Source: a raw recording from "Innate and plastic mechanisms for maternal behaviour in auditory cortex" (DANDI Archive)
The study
Mouse pups away from the nest emit ultrasonic distress calls, and virgin females can learn to retrieve them while co-housed with a mother and litter. The authors image calcium in auditory cortex neurons of female mice during tones, pup calls and calls morphed in tempo, asking how much sensitivity to calls is innate and how experience and oxytocin shape it.

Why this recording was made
It is one of many from virgins that heard slowed calls during co-housing while their oxytocin neurons were inhibited with halorhodopsin; this female (C57BL/6) was imaged 24 h after her first retrieval. Two-photon imaging in vivo of GCaMP6f, synapsin-driven in neurons; a cell brightens as calcium rises with firing. Pup calls with changed inter-syllable intervals were played, but sound times are not stored. The session name includes '71b', listed as a prototypical call, and a series of numbers whose meaning is not stated. One grey panel, 232 frames, 0.256 s apart, 59 s, cut from raw frames 23-256 of 1622. Running mean of 3 frames (0.8 s), light smoothing, fixed contrast, gamma 0.7, enlarged 1.5-fold; no motion or bleaching correction, so shifts of the whole image can mimic signal changes. Scale not recorded; the picture may be rotated or mirrored. The clip was not chosen for its content.

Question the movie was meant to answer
Which neurons, if any, change in brightness while the morphed calls are played, when, and singly or together?

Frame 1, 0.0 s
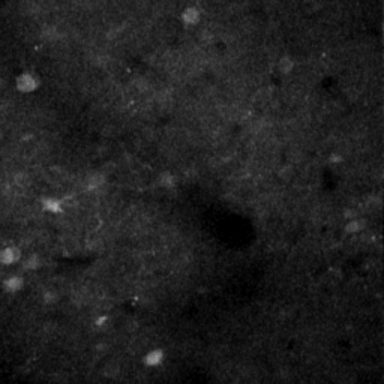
This is a patch of auditory cortex in an awake or anaesthetised (not stated) virgin female, where neuron cell bodies sit in neuropil, a mesh of dendrites and axons carrying thalamic and local cortical input. When a neuron fires, calcium enters through voltage-gated channels and binds GCaMP6f, which brightens within tens to hundreds of milliseconds and fades over roughly a second or less as calcium is cleared; the sensor therefore reports bursts better than lone spikes. In other work, auditory cortex responds sparsely to sound, with inhibition shaping which cells follow a given call tempo. The recording asks which cells respond to calls with altered syllable spacing, a day after she first retrieved pups, having learned with her oxytocin neurons inhibited.

At this moment about ten somata stand out from dim neuropil. Most are rounded; one star-shaped cell shows a process extending from its body, and several fainter bodies probably lie partly out of the focal plane. The large dark area is probably a blood vessel or its shadow, since vessels lack the sensor; smaller dark gaps could be capillaries or unlabelled cells. A single frame cannot separate firing from high resting calcium or strong sensor expression, so the bright cells are only candidates, and this frame serves as the comparison for later ones.

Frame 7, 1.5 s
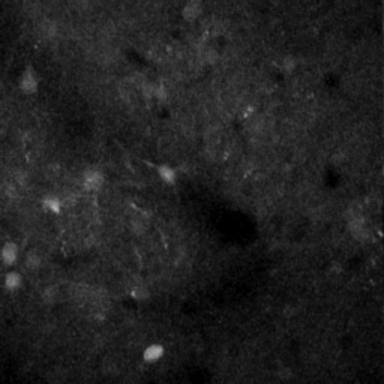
The brain most likely moved along the depth axis here, so the imaging plane now cuts the same cells at a different level. Sensor-free gaps change along with the neurons: the elongated gap near the paired somata fades, while a dark gap in the upper tissue becomes clearer. Calcium cannot cause that, but capillaries or unlabelled cells leaving and entering focus would. Breathing, licking or body movement could drive such a shift.

The neuron beside the large vessel goes from a faint blur to a sharp soma with a process, mostly in the last half second, as other neurites also appear. Meanwhile the topmost soma and the small cell near the bottom dim, and the upper-left soma becomes teardrop-shaped. The star-shaped neuron brightens from about 0.8 to 1.3 s, then dims. That timing could fit a brief burst, but its outline and process change too, so firing is unproven. The first frame is therefore a poorer activity baseline than I suggested.

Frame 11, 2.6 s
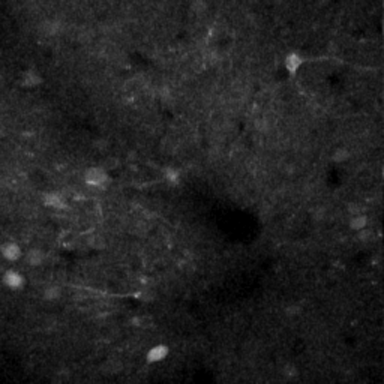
The neuron in the upper tissue, beside a small sensor-free gap, is the best candidate so far for a burst of firing. It was a faint blur until 2.0 s, became visible with a long, thin process by 2.3 s, and brightened further by 2.6 s. Its soma now has a bright rim around a dimmer centre, as expected for GCaMP6f kept out of the nucleus. Spikes spreading back into dendrites could raise calcium in soma and process together, but a plane shift could also bring both into focus. A later fade with its outline preserved would favour firing.

The plane is certainly still moving: the neuron beside the large vessel swaps one visible process for another as it dims, and a long neurite emerges piece by piece at lower left. The star-shaped cell keeps changing outline as it fades, weakening the burst reading. Without sound times, the new cell cannot be tied to a call.

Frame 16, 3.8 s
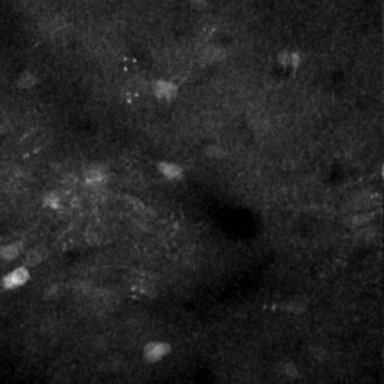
The brain moved abruptly again, now sideways as well as probably in depth, and no change here can be credited to firing. The upper-tissue neuron, my best burst candidate, fails the test I set: its long process shortens to a stub by 3.1 s while the soma stays bright, then the soma fades and splits into two blurred copies by 3.8 s. A plane sliding off the process and then the cell body explains this better than calcium clearance, though firing cannot be excluded.

From 3.3 s a new soma appears in the upper tissue just as the neuron beside the large vessel becomes a compact body and loses its process. Simultaneous recruitment is possible, but sensor-free gaps blur or vanish with them. By 3.8 s two bright puncta, perhaps boutons or spines, have each become similar small triplets, and the lower paired soma looks blocky: averaging displaced frames repeats each structure, so its brightness is unreliable too.

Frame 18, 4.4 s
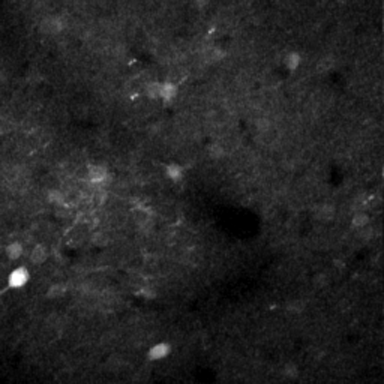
The brain is settling after its jolt, so the neurons regain their true shapes; this interval still gives no secure sign of firing. Each triplet of puncta closes into a tight pair, the soma that had split in two (the 2.6 s burst candidate) becomes one cell, and sensor-free gaps sharpen, as expected when successive averaged frames overlap again. That supports the displacement reading at 3.8 s.

The lower paired soma changes most, from a blocky patch to a compact, intensely bright body with a process by 4.4 s. Realigned copies can raise a soma's peak but not its total light, and this cell's total is now about three times its 3.1 s level, while the bottom neuron tightens with almost no change in total. More calcium, or a plane cutting nearer the soma's middle, must therefore contribute; a burst is possible but unproven. Its lack of a dim nucleus could reflect display saturation or sensor filling the nucleus. Beside it, two paler round somata become distinct without a comparable rise.

Depth has changed too: the faint upper-left soma disappears, and the bright patch near the tangled neurites fades into a blurred body. If the lower soma fades while keeping this outline, calcium clearance becomes more likely.

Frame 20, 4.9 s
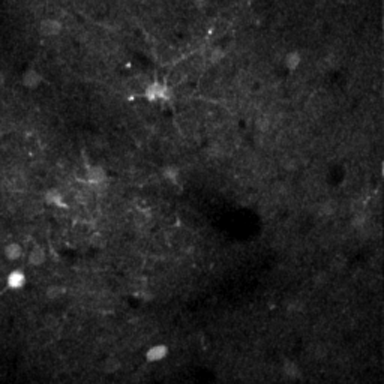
The plane has probably shifted in depth again as the sideways jolt dies away, opening a view of one neuron's dendritic arbor. The upper-tissue neuron that appeared at 3.3 s is a two-lobed patch; its fainter lobe brightens about threefold from 4.4 to 4.9 s while the other holds steady, and thin, partly beaded processes extend from or align with it in several directions. Spikes invading the dendrites could raise calcium throughout such an arbor, making this a burst candidate. But the upper-left soma returns, the vessel-side neuron dims and exposes a different process, and a round soma near the far edge fades, so refocusing is at least as likely. Its shape suggests a multipolar cell, possibly an interneuron.

Paired puncta merge into single spots as the averaged frames align; one now appears joined to this soma, so it may be a dendritic swelling or a process crossing the plane. The two lobes could be touching cells or a cell still doubled by displacement.

The lower paired soma becomes rounder and slightly smaller but stays very bright, so calcium clearance remains unproven.

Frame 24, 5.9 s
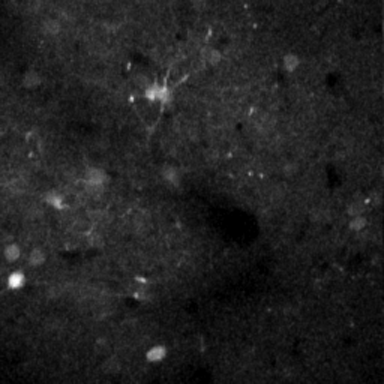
The brain probably keeps moving in depth, after another small sideways jolt, and no neuron fires convincingly. The upper-tissue neuron exchanges its long, spreading dendrites for short upward branches and a forked downward one, while its soma stays bright. Calcium clearance could dim an arbor but not swap its branches, which weakens the burst reading. Puncta double at 5.1 s and start to merge by 5.9 s, so the sideways motion had not died away as I suggested.

Other cells agree: the upper-left soma and tangled neurites fade, a round soma near the far edge sharpens, and sensor-free gaps change shape. New puncta, possibly boutons or neurite cross-sections, appear from about 5.6 s. The cell with the hooked process dims, then recovers by 5.9 s, which could be activity or refocusing.

The lower paired soma has stayed intensely bright for 1.5 s, too long for one brief burst; sustained firing, high resting calcium or heavy sensor expression fit better.

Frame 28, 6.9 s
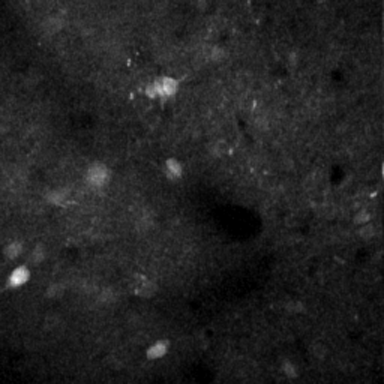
The brain holds fairly steady until 6.4 s, then moves in depth and sideways, mostly between 6.7 and 6.9 s, so no neuron shows a secure burst. The vessel-side neuron changes from a faint blur to a compact, bright soma, but the hooked cell blurs away and the elongated sensor-free gap nearby shrinks at the same step. The same pairing of a sharper vessel-side cell and a fading gap occurred by 1.5 s, so the plane may be revisiting a similar depth.

The pale round soma near the hooked cell brightens more gradually from 6.4 s. Slow calcium build-up is possible, but its edge softens too, so changing focus could explain it. The upper-tissue neuron loses most visible dendrites and becomes a cluster of rounded lobes, either touching cells or partly displaced copies. The lower paired soma's new oval shape is probably motion smear, since the bottom neuron gains a second lobe in the same direction. Its total light falls by about a third from 5.9 to 6.4 s and recovers by 6.9 s as the tissue shifts, so its brightness depends partly on depth rather than being a simple steady signal.

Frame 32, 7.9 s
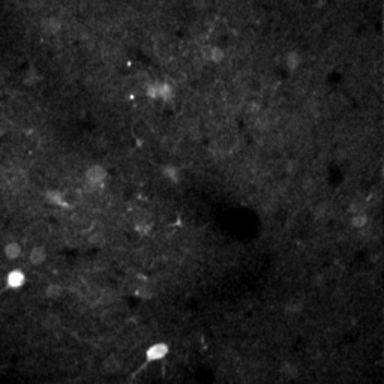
The bottom neuron probably fires: its light roughly doubles between 7.2 and 7.9 s, one process becoming visible by 7.4 s and a second by 7.9 s, as calcium entering soma and dendrites would do. Better focus alone is a weak explanation, because the paler somata gain crisp edges with little change in brightness, and the bottom soma is now more than twice as bright as at 5.9 s, when the surrounding tissue looked similar. It lacks a clear dim nucleus, so sensor may fill the nucleus.

The brain meanwhile settles sideways and the imaging plane moves to another depth, mostly from 7.4 to 7.7 s, so other neurons swap visibility without clear proof of firing. Paired puncta close into single sharp points as the upper-tissue and vessel-side neurons blur and dim. The elongated sensor-free gap near the paired somata returns as the vessel-side cell fades, reversing the 6.9 s change. A three-pronged neurite, probably a dendritic branch point, appears near the vessel.

The lower paired soma becomes round and brighter, which supports the smear reading; its display is now probably saturated, hiding any further rise. The upper-tissue neuron stays two-lobed although the puncta are now single, so I now favour two touching cells over displaced copies.

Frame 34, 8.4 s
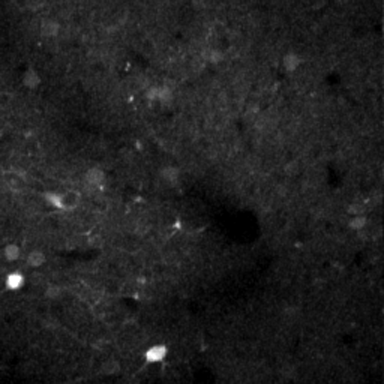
The imaging plane is probably still sliding in depth, with a small sideways shift by 8.4 s, so this half second adds no new secure firing. The elongated sensor-free gap near the paired somata joins from two dark patches into one continuous strip, as expected if a capillary enters the plane lengthwise. Meanwhile the vessel-side and upper-tissue neurons fade further, a patch of neurites near the vessel disappears, and the upper-left soma returns.

The hooked cell brightens clearly while a thin rim closes around a dark centre beside it. This could be cytoplasm around a GCaMP-free nucleus, or neurites passing around an unlabelled cell. The hook I called a process may therefore have been part of this rim. Because new structure appears with the brightening, refocusing explains it better than calcium.

The bottom neuron holds nearly all the light it gained by 7.9 s, and both processes remain visible though fainter, which fits calcium that has not yet cleared even though its outline turns blockier. The lower paired soma remains saturated.

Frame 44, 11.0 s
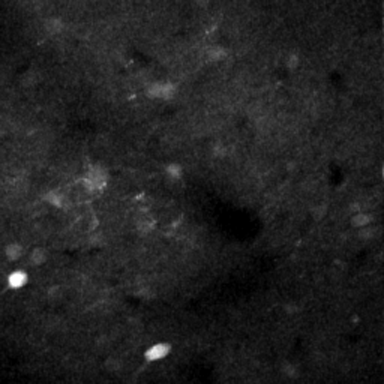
The brain first drifts slowly in depth, then jolts sideways and in depth between 10.5 and 11.0 s, so no neuron shows secure firing. During the slow phase the hooked cell keeps a bright soma, but the rim beside it disappears by 9.7 s and a long, thin process emerges from the soma by 10.2 s. Soma and rim therefore separate, which favours the rim being neurites or another cell rather than part of the hooked one. One punctum between this cell and the vessel sharpens by 9.0 s and stays bright for about 1.5 s, more like a neurite in focus than a brief calcium event.

At the jolt the vessel-side and upper-tissue neurons brighten together, which could look like joint recruitment. However, the hooked cell blurs and the elongated gap breaks up at the same step. This is the third such vessel-side/gap pairing, after 1.5 and 6.9 s, strengthening the case for a revisited depth. Smeared puncta and the two brightest somata, stretched the same way, confirm the displacement.

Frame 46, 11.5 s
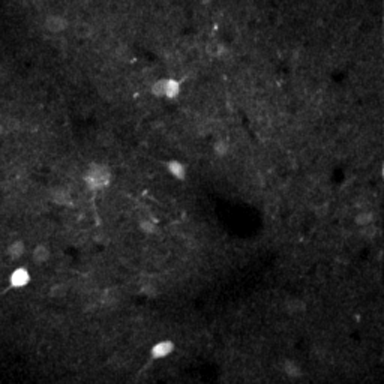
The brain settles at a depth that resolves the upper-tissue pair, giving the best burst candidate so far, though still not a secure one. By 11.5 s the pair is clearly two touching neurons, which supports the 7.9 s reading: a bright one with a short process, overlapping a paler one. The bright cell gains strongly over half a second while its neighbour mainly sharpens. A purely sideways realignment should have helped both, so firing in one cell is possible, but a slightly different depth for each would do the same.

The vessel-side neuron brightens in step, becoming a tapered soma with a thin process. Joint activity is possible, yet a small soma beside the tangled neurites fades, their branches rearrange into one descending process, and a thin sensor-free gap, probably a capillary, appears elsewhere. Refocusing therefore remains the simpler shared cause. If either bright cell dims while its process and neighbours hold their shape, calcium clearance would become likelier.

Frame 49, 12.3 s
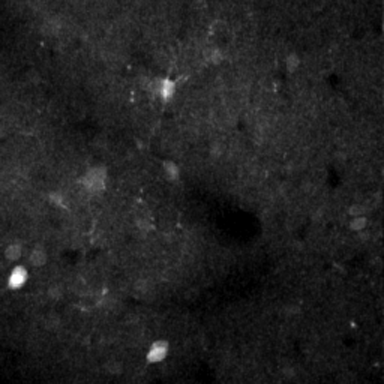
The brain jolts sideways again while the imaging plane slides in depth, so neither burst candidate passes the test I set at 11.5 s. The vessel-side neuron dims from 11.8 s, at a rate GCaMP6f decay could match, but its soma blurs and its thin process disappears. Nearby, the neurites over the large round soma and the descending process fade together, the thin capillary-like gap shrinks to a spot, and the gap near the paired somata darkens as two patches. This again links a fading vessel-side cell to a clearer gap, favouring refocusing over calcium clearance.

The bright upper-tissue neuron peaks at 11.8 s and loses about 40% of that by 12.3 s, as its paler partner dissolves into haze. It then shows short upward branches and a faint downward process, resembling its 5.9 s view, so the plane has probably returned to its dendrites. A short burst remains possible, but the soma narrows and its neighbours fade with it, so the decline is not clean calcium clearance. Its doubled side process may be a displaced copy, since puncta split into vertical pairs and the two brightest lower somata turn lobed.

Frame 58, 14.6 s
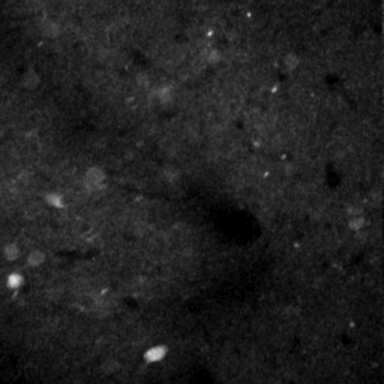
The imaging plane probably slides back toward the depth seen at 8.4 s, and no neuron fires convincingly. As then, the vessel-side and upper-tissue neurons fade to haze while the elongated sensor-free gap joins into one strip by 14.6 s, further evidence for a revisited depth.

The upper-tissue neuron drops sharply by 12.8 s, rebounds modestly at 13.1-13.3 s with its side process still visible, then fades over about a second. A small burst followed by calcium clearance could fit, but soma and dendrites blur away as separate sharp puncta, perhaps boutons or neurite cross-sections, emerge across the tissue nearby. Parallel neurites near the tangle likewise appear by 12.8 s and vanish by 13.8 s.

The lower paired soma, bright for some ten seconds, shrinks and dims by 14.6 s as a short process or punctum appears below it. That shape change favours the plane leaving its centre over falling calcium, so its display brightness depends partly on depth. The bottom neuron stays bright, so the dimming is not shared by all cells.

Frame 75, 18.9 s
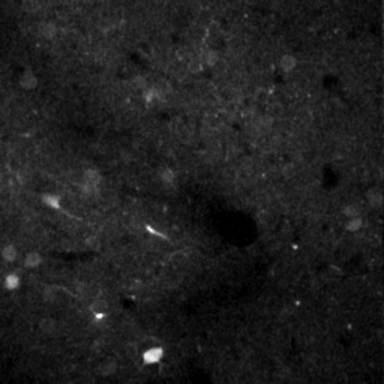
The bottom neuron probably fires again: after dimming slowly, it brightens by about 70% between 17.7 and 18.4 s, gains short processes and is still bright at 18.9 s, while the pale somata and the elongated gap hold steady.

Elsewhere the imaging plane probably slides through several depths, after a sideways jolt near 15 s, so cells come into view in sequence rather than clearly firing together. The vessel-side neuron shows a process at 15.4 s, then fades. In the upper-tissue pair, the partner that was paler at 11.5 s is now much the brighter cell: it extends long dendrites by 16.1 s, and these mostly vanish by 17.2 s as its soma peaks and dims over about two seconds. A burst is possible, but the loss of dendrites fits refocusing better.

From 16.4 s a neurite between the hooked cell and the vessel brightens for over two seconds while its thin tail shortens, as if the plane were following an obliquely running process; local calcium could add to this. The hooked cell regains its long process, as at 10.2 s. By 18.9 s an intense spot lies beside a faint round outline near the tangle, possibly the edge of another neuron or its dendrite.

The elongated gap remains as the vessel-side cell returns, so that pairing is less reliable than I claimed. The lower paired soma dims further.

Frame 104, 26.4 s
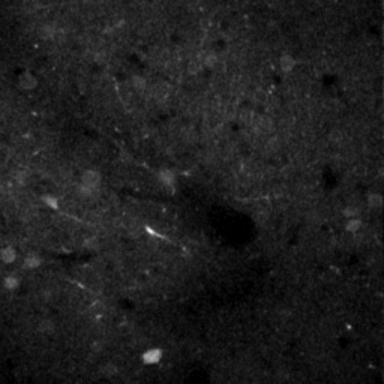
The imaging plane probably moves back and forth through a tangle of dendrites or axons, so the neurites light up in alternation without secure firing. By 21.5 s the intense spot dims and its round outline vanishes, while a branching neurite, an oblique rod and a curved process appear nearby. They weaken at 22.5 s, strengthen at 23.8 s, then mostly fade. The neurite between the hooked cell and vessel does nearly the reverse, dimming to a stub by 23.8-25.1 s and returning by 26.4 s with a longer tail. The hooked cell's long process returns with it, and the vessel-side soma gains short processes. Local calcium could contribute, but emerging branches favour refocusing. The spot outlasts its outline, so it is more likely a crossing process than that neuron's edge.

The bottom neuron loses about 40% of its light between 18.9 and 26.4 s while keeping its outline, which fits calcium slowly clearing, or firing waning, after the 18.4 s rise. The lower paired soma keeps a compact shape while fading toward its pale neighbours' brightness. Its loss could likewise be waning calcium, though depth drift could also explain it.

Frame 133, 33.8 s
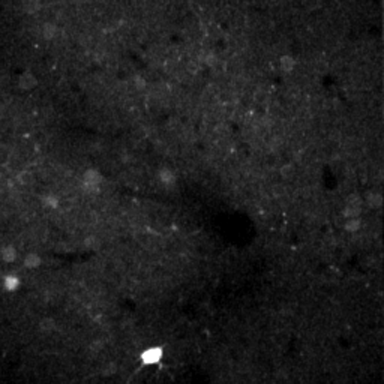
Two neurons probably fire one after the other, the most convincing activity so far. The bottom neuron rises for a third time from about 28.3 s and saturates most of its soma on the display by 30.2 s, as dendrites appear around it. It stays bright through 33.8 s, longer than GCaMP6f would take to clear one brief burst, so firing is probably sustained or repeated. The lower paired soma is still pale at 31.5 s, then climbs about fivefold to 33.3 s. Its two pale neighbours and the elongated gap barely change, so refocusing alone is a poor explanation.

Branching neurites near the bottom neuron emerge at 30.2 s and weaken by 33.8 s. They could be its calcium-filled dendrites, but the hooked cell loses its long process and the neurite near the vessel fades, so depth still shifts somewhat.

The lower paired soma's rise after its slow fade weakens my earlier view of a steady signal from resting calcium or expression. Without sound times, neither response can be tied to a call.

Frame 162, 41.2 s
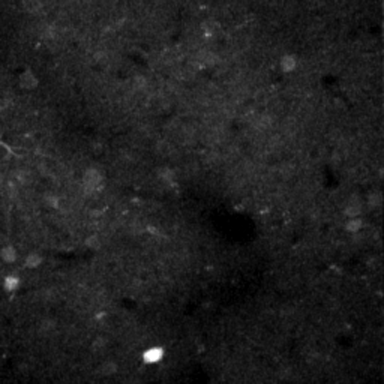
The lower paired neuron probably fires more strongly, and the upper-tissue neuron that was the 2.6 s burst candidate gives a clear calcium event. The paired soma brightens from 34.3 to 35.3 s with a short process below, stays intense to 36.4 s and dims by steps to 41.2 s. One pale neighbour doubles by 35.1 s and fades over about five seconds; the other neighbour and the elongated gap barely change. Two adjacent cells may therefore have been active together, although processes coming into view leave a depth shift possible.

The round upper-tissue neuron, with a process on the same side as at 2.6 s, brightens by 36.6 s, dips at 37.4 s and peaks at 38.1 s at about five times its resting signal, then loses half the gain in little more than a second. Its rim, dim nucleus and the dark gaps beside it keep their shape, so calcium fits better than refocusing. The dip coincides with a brief blur of the whole image and may not separate two bursts.

The neurite between hooked cell and vessel peaks at 35.6-36.9 s and fades to 41 s while largely keeping its shape, making local calcium more plausible than before. Branches near the tangle appear at 37.4 s as the bottom neuron loses its dendrites, so the plane probably moved then. The bottom soma's saturated area shrinks after 37 s, an early sign of decline. A forked neurite emerges at the tissue edge by 41.2 s, probably through refocusing.

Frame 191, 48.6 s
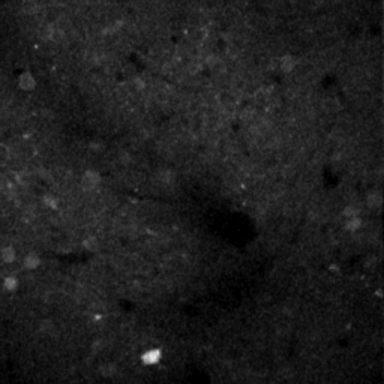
The upper-left neuron probably fires as the lower paired neuron brightens again, their rises starting within about half a second of each other. The upper-left soma gains more than fourfold between 41.2 and 42.2 s around a dim nucleus, loses over half of that gain by 43.5 s and fades slowly afterwards. Its outline, short process and the dark spot beside it remain recognisable to 48 s, so calcium clearance fits better than refocusing. The lower paired neuron nearly doubles by 42.0 s, then dims gradually to 48.6 s into a compact, round soma. Its two pale neighbours and the elongated gap hold their shape, which supports waning activity, although its short process fades too.

The bottom neuron leaves display saturation between about 42 and 45 s and by 48.6 s has lost over a third of its plateau signal. Such a slow fall is more like firing that dies away, or slow calcium handling, than one GCaMP6f transient.

Depth is still shifting a little. A chain of puncta in the upper tissue, perhaps axonal boutons, sharpens through 45.1 s and fades by 48.6 s, while the forked edge neurite disappears and a thin dark strip, probably a capillary, clears beside the large vessel.

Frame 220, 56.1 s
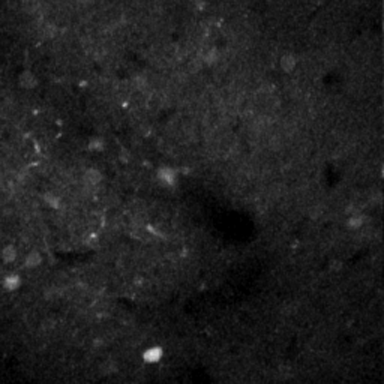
The imaging plane probably returns to a depth seen near 26.4 s, which brings the vessel-side neuron's dendrites back into view; firing is possible but less certain. Its soma is faint at 51.2 s, then by 52.2 s a brighter body appears with a long process, and by 53.5 s several radiate from or line up with it. The same processes, the hooked cell's long process and the brightened neurite near the vessel appeared together around 26.4 s, and sensor-free structures match that time better than other moments. At first the soma is no brighter than it was then; by 53.8 s it exceeds that level by roughly 40%, which could reflect added calcium.

The dendrites fade from 54.8 s while the soma stays bright. Thin dendrites usually clear calcium faster than the cell body, but a plane leaving them would look the same. A punctum also opens into a beaded fibre, and by 56.1 s the capillary-like strip has largely faded.

The lower paired neuron probably fires again: its light triples between 54.0 and 55.6 s while its pale neighbours stay constant, then eases slightly as its outline turns blocky. The bottom neuron stays bright.

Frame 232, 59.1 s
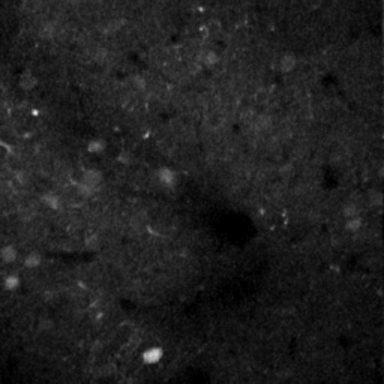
The imaging plane jolts between 56.1 and 57.1 s and then drifts in depth, so the dendrites that light up are probably refocused rather than newly active. Neurons and the elongated gap blur at 56.6 s. By 57.1 s a branching process crosses or joins the large round soma as neurites sharpen around it. It persists through 58.1 s and fades to a stub by 59.1 s while that soma holds its shape. Calcium clearance could dim it so, but a beaded process, perhaps an axon with boutons, emerges beyond the vessel meanwhile.

The lower paired neuron peaks near 56.6 s, then dims into a compact soma while its pale neighbours persist, which suits waning firing, although the peak coincides with the jolt. The vessel-side soma brightens by about half with the jolt and falls back as it loses its processes, so its signal follows focus. The bottom neuron stays bright.

Across the clip, the likeliest active cells are the bottom and lower paired neurons, each rising several times, with single later events in the round upper-tissue neuron (38.1 s) and the upper-left neuron (42.2 s). The vessel-side neuron is doubtful. Most rises are staggered, though the upper-left and lower paired neurons start almost together near 41.5 s. Without sound times, none can be called call-responsive.

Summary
Spikes let calcium into auditory cortex neurons, GCaMP6f brightens, and pumps and exchangers clear the calcium. This recording reports that chain in somata and neurites, but brain movement also carries cells through the imaging plane.

From 0 to about 16 s, repeated jolts and depth shifts dominated. A pair of touching upper-tissue neurons and the vessel-side neuron brightened mainly with these shifts. The lower paired neuron was intensely bright from 4.4 s to about 14 s, partly following displacement, then faded until about 31 s.

The bottom neuron rose three times, at 7.2-8.2, 17.7-18.4 and 28.3-30 s, fading over many seconds each time; its display saturation ended by about 45 s. The lower paired neuron rose at 31.7-33.3, 34.3-35.3, 41-42 and 54-55.6 s. A round upper-tissue neuron peaked at 38.1 s and the upper-left neuron at 42.2 s. At 59.1 s the bottom neuron remained brightest.

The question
The movie answers this partly for activity and not at all for call responses. The bottom, lower paired, round upper-tissue and upper-left neurons are the strongest candidates, because their outlines and sensor-free gaps largely held during these rises. The vessel-side neuron at 52-54 s is doubtful: the same dendrites appeared near 26.4 s at a matching depth.

Most cells rose singly. Exceptions are the lower paired neuron with one pale neighbour near 35 s, and with the upper-left neuron near 41.5 s; two coincidences do not show coordination. Joint changes at 11.0 s came with movement. In a recording of the same field during pure tones, the bottom and lower paired neurons also rise and fade repeatedly, so such rises are not specific to calls. Without sound times, call responses, spontaneous firing and movement-related firing cannot be separated, and nothing here isolates experience or oxytocin.

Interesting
First, the two most active neurons lack a dim nucleus and change over many seconds, whereas the two rimmed neurons lose half their gain in one to two seconds. Sustained firing could explain this, but neurons with GCaMP-filled nuclei show abnormal calcium activity elsewhere [PMC9699699]. Confidence is moderate; electrical recording from both kinds of cell would test it.

Second, the vessel-side neuron and the touching pair brighten with displacement here and at a jolt in the tone recording, so refocusing is likely. Depth can be tracked with dye-filled vessels [PMC7318612]; doing so would test it.

Third, the neurite near the vessel brightens near 18.7, 26.9, 36 and 53 s with similar slow fades. Local calcium is possible, but two peaks coincide with the revisited depth, so confidence is low. Fast volumetric imaging would separate these.

